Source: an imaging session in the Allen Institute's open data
# One VIP neuron tends to fire during a picture when the mouse is aroused, and after it when the mouse is quiet

VIP interneurons of the visual cortex are known as cells that switch on when a mouse runs. Four of the five recorded in this session do so. The fifth is no more active during running than at rest. What changes with the animal's state is the timing of its occasional bursts. When the pupil is wide, they come about 0.2 s after a picture appears. When the pupil is narrow and the mouse has stopped working, they tend to come about 0.6 s after, when the picture is already gone.

A second cell has the well-known VIP response to a missing picture, but in the resting mouse that response was absent at first and emerged during the hour. Both effects were visible because this mouse seldom ran, gave up on its task twice and came back once. They are observations on single cells in one animal. They show what a VIP neuron can do, and say little about how many do it.

## The circuit and the experiment

VIP cells are inhibitory neurons named for a peptide they make, vasoactive intestinal peptide. They inhibit somatostatin interneurons, which inhibit the excitatory pyramidal cells and also inhibit the VIP cells in return. VIP activity can therefore release pyramidal cells from inhibition, although the outcome depends on the stimulus (Dipoppa and colleagues, 2018). Experience matters too. In the task used here, VIP cells are driven by novel pictures. With familiar pictures they are suppressed, and they ramp up in the gaps between them (Garrett and colleagues, 2020).

The five cells lay 175 micrometres deep in the primary visual cortex of a six-month-old female mouse, 80 to 400 micrometres from one another. They were imaged 31 times a second with the calcium indicator GCaMP6f. For an hour, a natural picture flashed for 0.25 s every 0.75 s. The mouse earned water by licking when the picture changed, and 185 flashes were omitted without warning. The eight pictures were fairly new to the mouse, which had seen them in only one earlier session. Five minutes of grey screen came before and after the task, and a short repeated film came last.

Activity is given as a percentage change in fluorescence. The cells were dim against a bright background, so the percentages are best compared within a cell. Some screen light reached the detector. It confirmed the stimulus timing to within one imaging frame, and it was subtracted along with the glow of the surrounding tissue.

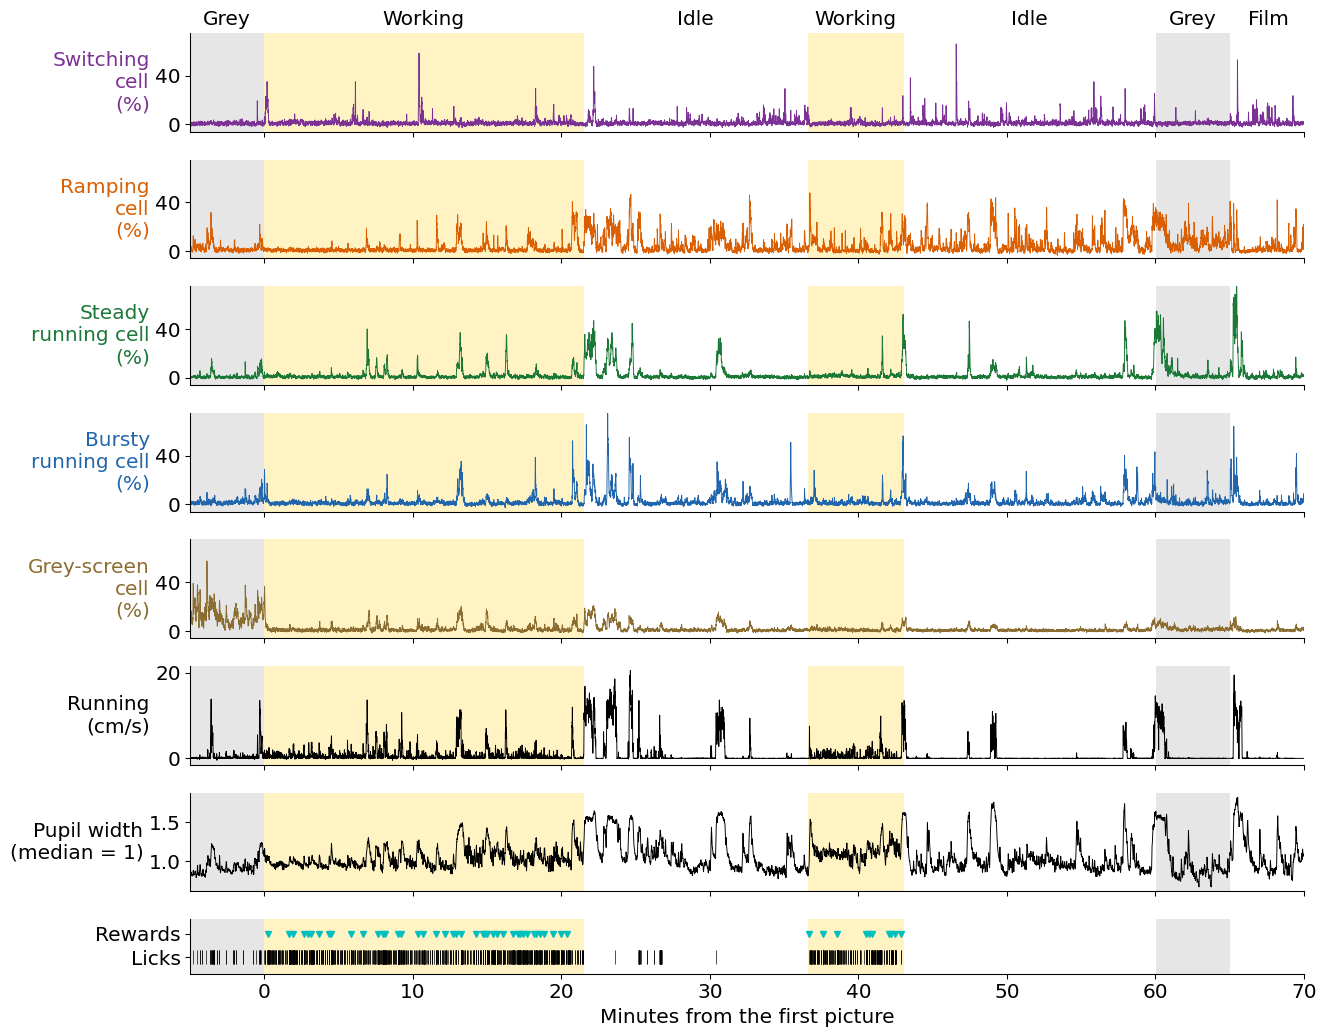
The mouse worked for 22 minutes, idled for 15, worked for another 6 and then never licked again. While working, it caught 47 of 68 changes, though it also licked at over a quarter of the unchanged pictures that came when a change was possible. While idle, it let all 188 changes pass. It ran for only 9% of the session, in 31 bouts. The cells are named in the figure for their most distinctive habits.

## 1. One cell changes its timing with the animal's state

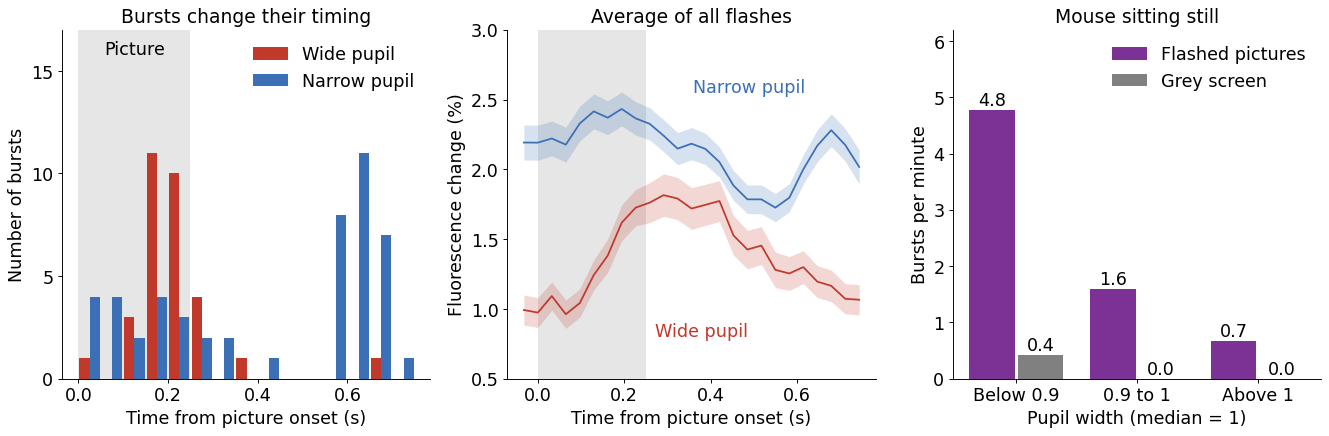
The switching cell produced occasional abrupt rises in calcium, presumably bursts of spikes. In the third of flashes with the widest pupil, 28 of its 31 bursts began 0.1 to 0.3 s after picture onset. One of the eight pictures accounted for 18 of the 31, and 16 of those came in just two series of its repeats.

In the third of flashes with the narrowest pupil, only 11 of 49 bursts came that early. Instead, 27 began 0.55 to 0.75 s after onset, at least 0.3 s after the picture had vanished. Each of these two windows would catch about 27% of randomly timed bursts. All but one of the 27 late bursts fell in the idle periods, and they were almost confined to the second half hour. The picture that most often preceded them had evoked no bursts at all with a wide pupil.

The switch also appears in the average of all flashes. It far exceeded what arose when the pupil record was shifted in time (p < 0.001), and it held after allowing for elapsed time.

The cell was in fact busiest at low arousal. In the motionless mouse it burst 4.8 times a minute when the pupil was under nine-tenths of its median width, against 0.7 times when the pupil was above the median. During running it burst about three times a minute. Its activity at rest correlated negatively with pupil width (−0.18), whereas that of the other four cells correlated positively (0.17 to 0.38). Low arousal alone was not enough, however. With an equally narrow pupil, the cell burst 0.4 times a minute on the grey screen and 6.5 times a minute in a short sample of the film. Its quiet-state bursts seemed to need something to see.

Which part of the state throws the switch is unresolved. Most wide-pupil bursts came near wheel movements, and once running and gaze were taken into account, pupil width explained little further. The early response to the favourite picture followed gaze. It averaged 6% when the eye was turned to one side, as it often was during arousal, and close to zero otherwise, even with a wide pupil. The eye movement probably brought an effective part of that picture into the cell's receptive field. Gaze less readily explains a burst so long after the picture ends.

My guess is that the late burst is a rebound. In immobile mice the visual cortex often falls into a 3 to 6 Hz rhythm (Senzai and colleagues, 2019), and the delay after the picture's end is one or two such cycles. The surrounding tissue showed no clear rhythm here, so this remains a guess. There is a precedent for the cell's preference for quiet states. Bugeon and colleagues (2022) found that most VIP types favour running, but one type, marked by reelin, favours stationary, synchronised states. That type is thought to lie in layer 1, above this cell, whose molecular type is unknown.

## 2. The other four follow running and arousal

Running was by far the strongest influence on the other cells. The steady running cell rose from 0.9% at rest to 19%, the ramping cell from 3.2% to 17%, the bursty running cell from 1.6% to 12% and the grey-screen cell from 1.7% to 7.9%. The switching cell went from 1.7% to 1.9%, no more than chance. Speed and pupil width together predicted 45 to 66% of the second-to-second variance of the four cells in held-out stretches of the task, and 2% for the switching cell.

These cells gave little warning of a run. In the second before the wheel turned, the pupil had already widened by 8%, but only the steady running cell had risen consistently, typically by 1% or less. The four reached half their running level 0.7 to 1.9 s after the start, well after the wheel had reached half speed, and they subsided over several seconds after the stop. Between runs, their fluctuations came 0.3 to 0.7 s ahead of those of the pupil, itself a sluggish sign of arousal.

They also differed in what they followed. The ramping cell was better predicted by the pupil than by speed (53% against 29% of variance). During 112 spontaneous dilations with no running or licking, it rose by 2.9%, while the other three rose by 0.8% or less. Movement of the brain is an unlikely source of these signals, because licking displaced the image more than running did (1.5 against 0.9 micrometres) and hardly changed the cells.

The probable cause is a shared modulatory input. In other work, acetylcholine axons in cortex stay active through running and long dilations, while noradrenaline axons track brief dilations (Reimer and colleagues, 2016). A slow input of this kind would fit a build-up lasting seconds, though neither transmitter was measured here.

## 3. Running reveals a different visual rhythm in each cell

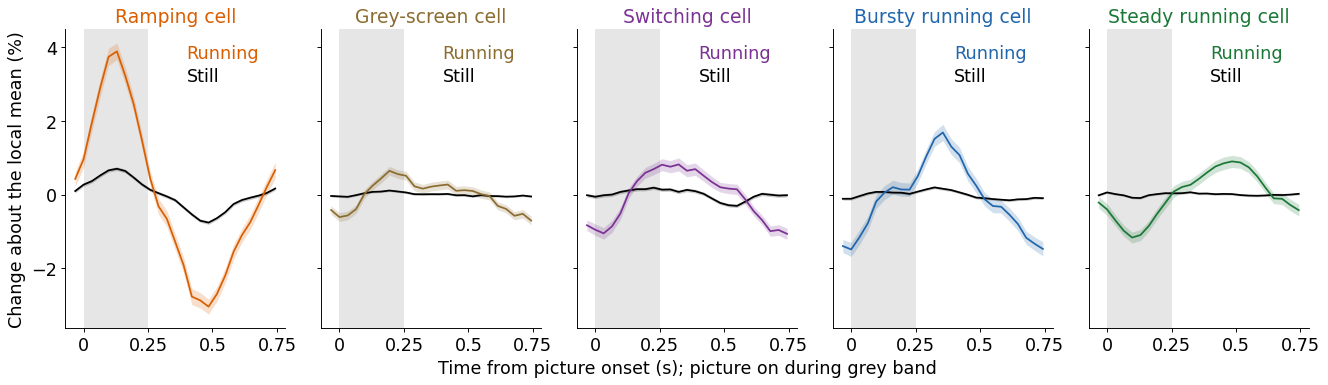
At rest, the repeated flashes barely moved these neurons. Measured from trough to peak of a smooth wave at the flash rate, the swing was 1.2% in the ramping cell, 0.1 to 0.3% in three others and undetectable in the steady running cell. During running, all five followed the flashes, with swings of 0.9 to 6.2%. In the four cells with a measurable resting rhythm, this was a five- to ninefold increase. In three of them average activity rose by a similar factor, but in the switching cell it did not rise.

The cells did not beat together. The ramping cell peaked 0.13 s after picture onset, at the end of a climb that had begun in the preceding gap. The grey-screen cell peaked at about 0.2 s, and the switching cell at about 0.3 s. The bursty running cell got a second push just after the picture disappeared, peaking at 0.36 s. The steady running cell dipped during the picture and peaked in the gap, near 0.5 s. Each cell's phase was the same, to within 0.04 s, in the earlier and later halves of the running data.

Patterns associated with novel pictures and with familiar ones thus coexisted in one small patch on the second day with these pictures. The likely mechanism is that running brings all the cells near threshold, where each one's own mix of visual excitation and inhibition can shape its spikes. The indicator is more sensitive at higher firing rates, which probably exaggerates the gain.

## 4. The omission response looks like release from suppression

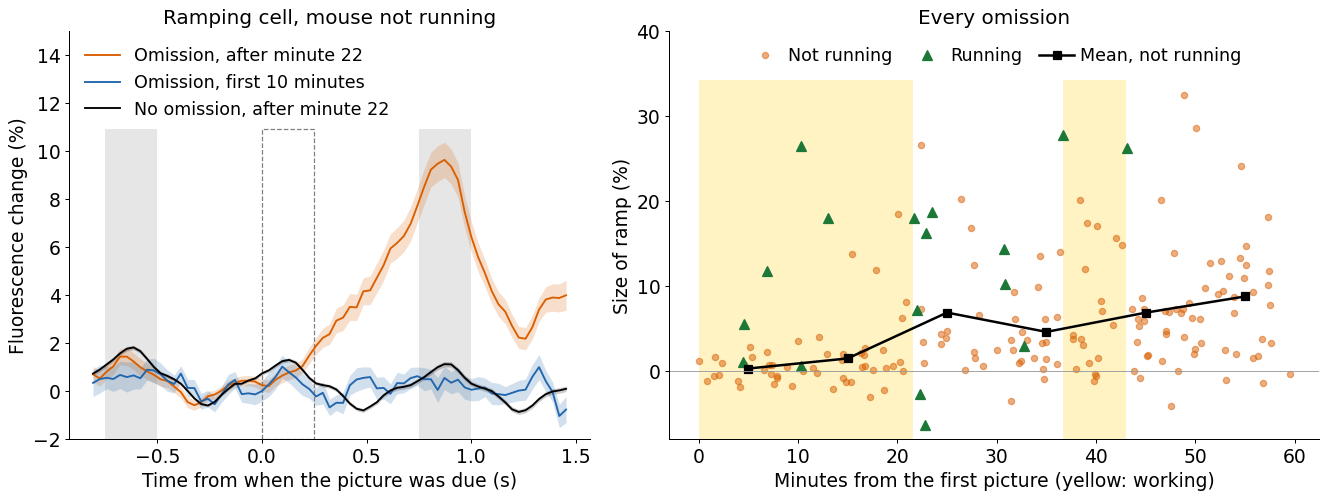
Only the ramping cell responded strongly when a picture was left out. It climbed by 5.7% on average, while the other four changed by 0.6% or less. The climb lasted until about 0.15 s after the next picture appeared, and then collapsed.

It is tempting to read this as surprise, but the climb was under way before the picture was due. It began about 0.2 s after every picture ended, whether or not an omission followed. Omitted and ordinary cycles were indistinguishable until about 0.25 s after the due time. At that point a real picture pushed the cell down, and without one it kept climbing, about three times as steeply. The size of the ramp did not depend on which picture was missing.

The cell also preferred a blank screen when nothing was expected. In the still mouse, at similar pupil widths, it averaged 8.1% on the final grey screen, 3.5% during the last ten minutes of flashes and 1.9% during the continuous film. The more of the time there was something on the screen, the quieter it was.

The simplest account is that pictures recruit inhibition onto this cell, perhaps from somatostatin neurons, and that it escapes as the inhibition fades. This agrees with the finding that VIP cells prefer low contrast (Millman and colleagues, 2020). It also agrees with electrical recordings in this task, in which visual cortical neurons ramp straight through the time of an omission (Nitzan and Buzsáki, 2025). Because the flashes always had the same rhythm, a learned timing signal cannot be excluded.

## 5. The ramp emerged during the hour

When the mouse was not running, the ramp measured 0.3 ± 0.3% in the first ten minutes and 8.8 ± 1.3% in the last ten (mean and standard error, 23 and 30 omissions). The average pupil width was the same in the two periods.

Most of the growth came around minute 20, near the end of the first working period, which might suggest that working suppresses the ramp. The mouse's return to the task argues otherwise. The ramp was 5.4% in the first idle period, 7.0% during the return and 7.5% in the last idle period.

The focus drifted during the session, and this may contribute, since the cell body was blurred and its signal may include a neighbouring VIP fibre. But its resting brightness rose by only about 30%, and the ramp grew in the out-of-focus glow around it as well. Moreover, the cell could already ramp early on if the mouse was moving. Six omissions during movement in the first 22 minutes gave 11% on average, close to the 12% of eleven later ones.

The circuit that makes the ramp was therefore probably in place from the start, and what changed was how easily the resting cell reached threshold. On the opening grey screen, too, it had averaged only about 2%. Growing familiarity with the pictures would fit earlier work, and so would a slow change in the animal as its thirst declined. One session cannot separate these. The growth is probably not peculiar to this cell, since Nitzan and Buzsáki also saw omission firing increase within sessions.

## 6. Changes register weakly, and choices hardly at all

Four of the five cells responded more to a changed picture than to the repeat just before it. The extra response was 0.6 to 1.1%, a small fraction of the effect of running, and it was gone by the next flash. The ramping cell and the bursty running cell still showed it when the mouse was idle and motionless. It is most simply explained by fresh, unadapted input from neighbouring excitatory cells.

While the mouse was working, no cell clearly distinguished the 47 changes it caught from the 21 it missed, though so few trials would hide a modest effect. No cell changed by more than about 0.3% in the half second before 270 bouts of licking. The switching cell responded more to caught changes than to changes in idle periods (2.1% against 0.6%), but its dependence on state could account for that.

Reward widened the pupil by 12% yet evoked no clear rapid response. Two cells rose by about 0.7% two to four seconds later, when the mouse was also moving more. Reward activates most VIP cells across the cortex during early learning of an auditory task, with slow responses over-represented in visual cortex (Szadai and colleagues, 2022). In this trained mouse, at most a faint slow component was apparent.

## 7. The same cells stay coupled without pictures

The division into four cells and one did not depend on the task. The four running cells had an average pairwise correlation of 0.64 during the flashes and 0.45 in each grey period, all of which included runs. During still periods it was 0.33 in the task and 0.24 on the final grey screen, so running supplied much of their shared activity but not all. The switching cell's correlation with any of them never exceeded about 0.2. Spontaneous and evoked activity thus had a similar grouping, as expected if a common arousal input couples the four.

The start of the task did change which cell was most active. During the opening five minutes, the grey-screen cell was by far the busiest, averaging 12% in the still mouse. It surged at the first pictures, fell silent in about seven seconds and averaged 1.2% at rest over the next ten minutes. Meanwhile the switching cell, whose favourite picture happened to come first, flared to 41% and then subsided. The abrupt silencing, with no matching loss of brightness in the other cells, suggests inhibition recruited by the pictures.

Against that simple reading, the grey-screen cell recovered only slightly when the grey screen returned an hour later. It had also been winding down before the task began, and by the end it had lost more than half its resting brightness, probably by drifting out of focus. Its early activity may have reflected the first minutes under the microscope as much as the blank screen.

## What this patch of cortex suggests

In this mouse, VIP activity depended far more on the animal's state than on its decisions. Four cells rose together over seconds, while pictures set each one's timing within a fraction of a second. If they act on somatostatin cells as VIP cells usually do, running would release nearby pyramidal cells from inhibition at several different moments of the flash cycle. The fifth cell shows that the VIP population need not fall silent in a quiet animal. At least one member becomes more active, and often fires after the picture has gone.

